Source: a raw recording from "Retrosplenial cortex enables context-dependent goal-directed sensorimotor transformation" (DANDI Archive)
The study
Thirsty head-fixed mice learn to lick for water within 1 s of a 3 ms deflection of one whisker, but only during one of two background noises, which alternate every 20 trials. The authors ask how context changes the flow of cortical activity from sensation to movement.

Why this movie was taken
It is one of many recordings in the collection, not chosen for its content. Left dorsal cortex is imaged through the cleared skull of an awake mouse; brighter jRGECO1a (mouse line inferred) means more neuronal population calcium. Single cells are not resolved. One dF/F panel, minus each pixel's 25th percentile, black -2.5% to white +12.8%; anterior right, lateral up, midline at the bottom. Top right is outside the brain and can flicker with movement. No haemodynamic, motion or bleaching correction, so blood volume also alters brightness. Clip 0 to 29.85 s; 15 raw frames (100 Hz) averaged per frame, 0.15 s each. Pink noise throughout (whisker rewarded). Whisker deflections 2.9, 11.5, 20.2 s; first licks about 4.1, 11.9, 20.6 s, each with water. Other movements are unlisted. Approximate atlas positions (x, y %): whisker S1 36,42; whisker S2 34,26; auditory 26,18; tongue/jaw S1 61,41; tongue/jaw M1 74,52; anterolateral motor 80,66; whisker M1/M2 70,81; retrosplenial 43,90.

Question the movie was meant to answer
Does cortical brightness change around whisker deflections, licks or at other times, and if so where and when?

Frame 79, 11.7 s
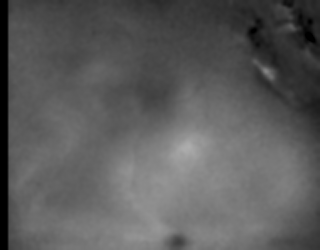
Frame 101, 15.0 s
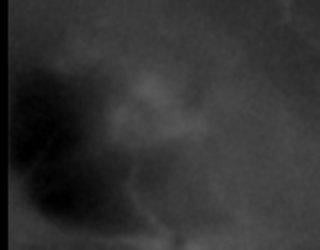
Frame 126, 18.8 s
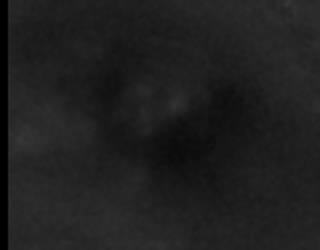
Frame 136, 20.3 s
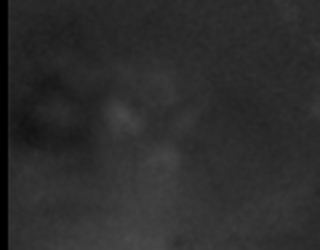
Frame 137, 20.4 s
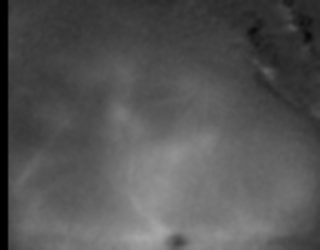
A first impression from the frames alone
The unexplained event at 27.6 s shares an outside-brain movement signature with the two fast-lick trials. Seen: at 11.7-11.8, 20.4 and 27.6-28.1 s the outside-brain region shows a similar arrangement, with dark blobs and one bright spot below them. The limb bursts at 1.5 and 24.6 s show a different, filament-like or rippled pattern. In each of the three cases medial sensorimotor cortex brightens with it and tongue/jaw S1 becomes compact soon after. In trials two and three the pattern appears in the 0.15 s frame before the frame containing the recorded lick. Inference: it may mark mouth opening or another lick-linked movement that precedes spout contact, so the broad activation could follow movement onset rather than the deflection, and 27.6 s could be an unlisted lick or an attempt. My notes used this region only as a general movement flag.

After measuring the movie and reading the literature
Tissue beside the brain betrays probable unlisted licks
In brain movies of thirsty mice, a repeatable pattern in tissue beside the brain appears at 6 of 7 recorded first licks and also at unlisted moments, including 27.6 s in this movie, which was therefore probably a lick or attempted lick that the event list leaves out, although no jaw video was available to prove it.

No jaw video or sensor trace was available, so what follows is a well-supported inference about movement, not a sighting of a mouth.

In this movie the tissue beside the anterolateral cortex takes on one fixed arrangement, dark blobs above a bright spear, at 11.7-12.3, 20.4-21.3 and 27.6-28.2 s. Scored on every frame it is nearly all-or-none. It is absent from the limb bursts at 1.5 and 24.6 s. The first reader's observation is right, with two additions: a fourth, brief bout at 22.05 s, and no pattern at the listed 4.1 s lick.

Is it licking? Templates made only from uncued events find 6 of 7 listed first licks in three movies, against 0.8 expected by shifting; a strict threshold leaves 4 of 7, losing the second mouse. A fourth movie shows it around its only lick, outside the laser spot. It never falls in the 2 s before nine trial onsets, when the task demands no licking (P about 0.01), whereas the limb-burst pattern does. The four trial intervals with unlisted bouts are longer than the six without, as if the mouse had reset the no-lick timer. That test was thought of afterwards; without two weak events P is 0.036.

Cortex agrees in this mouse: 37 of 38 frames with compact tongue/jaw S1 activity coincide with the pattern. It does not agree in the second mouse, where the correlation is 0.09 and general limb activity follows the tissue better. I therefore claim a lick marker for mouse PB188 and only a likely one for the other. For 27.6 s an unlisted lick or attempt is about 75% likely.

The marker is imperfect. At 22.05 s it lacks the tongue/jaw response and is probably a body jerk. At 4.1 s both are missing, amid strong limb activation and 1.2 s after the deflection, beyond the 1 s window; a paw contact or label problem is possible.

The wider suggestion that activation follows movement onset is not supported. In four uncued events of PB188, retrosplenial and whisker-motor cortex reach half-maximum 0.02-0.10 s before the tissue; in the second mouse they come about 0.15 s after. Both are at or below frame time. Some medial brightening may be vascular or optical, since vessels appear with it, and the tdTomato movie contains no licks.

Averaging and baseline subtraction cannot produce a recurring pattern, though they blur its onset. The nearest paper is the source itself, which tracks jaw opening by video, with onset at 103 ms. Neither there nor in searches did I find this in-image marker. It is a modest technical addition to a known fact.

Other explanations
1. A marks any strong body movement. Against: absent in limb bursts at 1.5 and 24.6 s and in the 12-14 s limb burst of rec_16214103, viewed only (the template score there rose to 0.54 in later trials, a check, so this check is imperfect). For: 22.05 s; limb S1 also correlates with A, r = 0.29, 0.55 and 0.65 in the three movies, most in rec_16213821, where this rival remains open. About 15% for 27.6 s.
2. Jaw or facial movement without spout contact (chewing, grooming, swallowing). Not excluded for any single event; longer trial intervals argue for contact. About 20% for 27.6 s, overlapping 'attempt'.
3. Whole-image shift, blood or optics creates both A and the activation. Vessels and midline become visible with A, so part of the medial brightness may be of this kind. Does not explain compact tongue/jaw S1 with A and not at 22.05 s. The tdTomato movie opened has no licks, so the needed control cannot be run. About 10% as main cause.
4. Laser artefact in rec_16214103: the bright spot at 1.0-2.0 s is the laser; the dark blobs at 1.1-1.5 s remain outside it.
5. The 4.1 s lick is a false contact (paw, body) or label problem: 1.2 s listed latency exceeds the 1 s window, and A and compact tongue/jaw S1 are both absent. About 55%, inferred; a lick that does not move this tissue is the alternative.

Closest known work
Nearest: PMC13313688 (opened, passages): same data; jaw opening tracked by video, starting about 103 ms after the deflection. Same: lick movement begins well before late events such as spout contact. Differs: video, stimulus-aligned averages. Left as new: only the in-image marker and the probable unlisted licks.
PMC8285666 (opened, passages): whisker-to-delayed-lick task, widefield imaging with jaw, tongue and lick-sensor traces; uninstructed orofacial movements could correlate with activity across the brain, and some neurons change in the 200 ms before lick onset. Differs: delayed cue, movement from video.
PMC6859494 (abstract only): tongue-jaw motor cortex in a whisker-to-lick task.
PMC7332290 (abstract only): home-cage widefield imaging with licking task and movement-triggered signals.
PMC10255067 (abstract only): spontaneous licking versus forelimb movement neurons in ALM.
Two searches for movement read from tissue outside the brain in imaging frames found nothing matching; such searches match titles and abstracts only.

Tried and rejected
- One template for all movies: maximum 0.55 at zero shift, at frames 15 and 13 around the only lick of same-mouse rec_16214103 (median 0.20), but no useful match in rec_16214078 or other mice. Each movie needs its own.
- First rec_16214103 template overlapped the laser spot; discarded.
- rec_16213821: scores noisier (0.6-0.8); uncued bouts at 8.4-9.3 and 18.2 s have no compact tongue/jaw S1 (at most 3 and -4).
- Outside-brain flicker as such: large in the tdTomato mouse without licks, so amplitude is not a lick marker.
- Onset order of cortex against tissue: mixed across mice and at or below frame time; no claim of a lead.
- Processing: 15-frame averaging blurs onsets by up to 0.15 s and hides single lick cycles; 25th-percentile subtraction and smoothing are fixed per pixel or frame and cannot make a pattern recur at these times. dF/F in dim tissue magnifies small shifts, so A's size has no meaning. The 30 s excerpts limit counts.

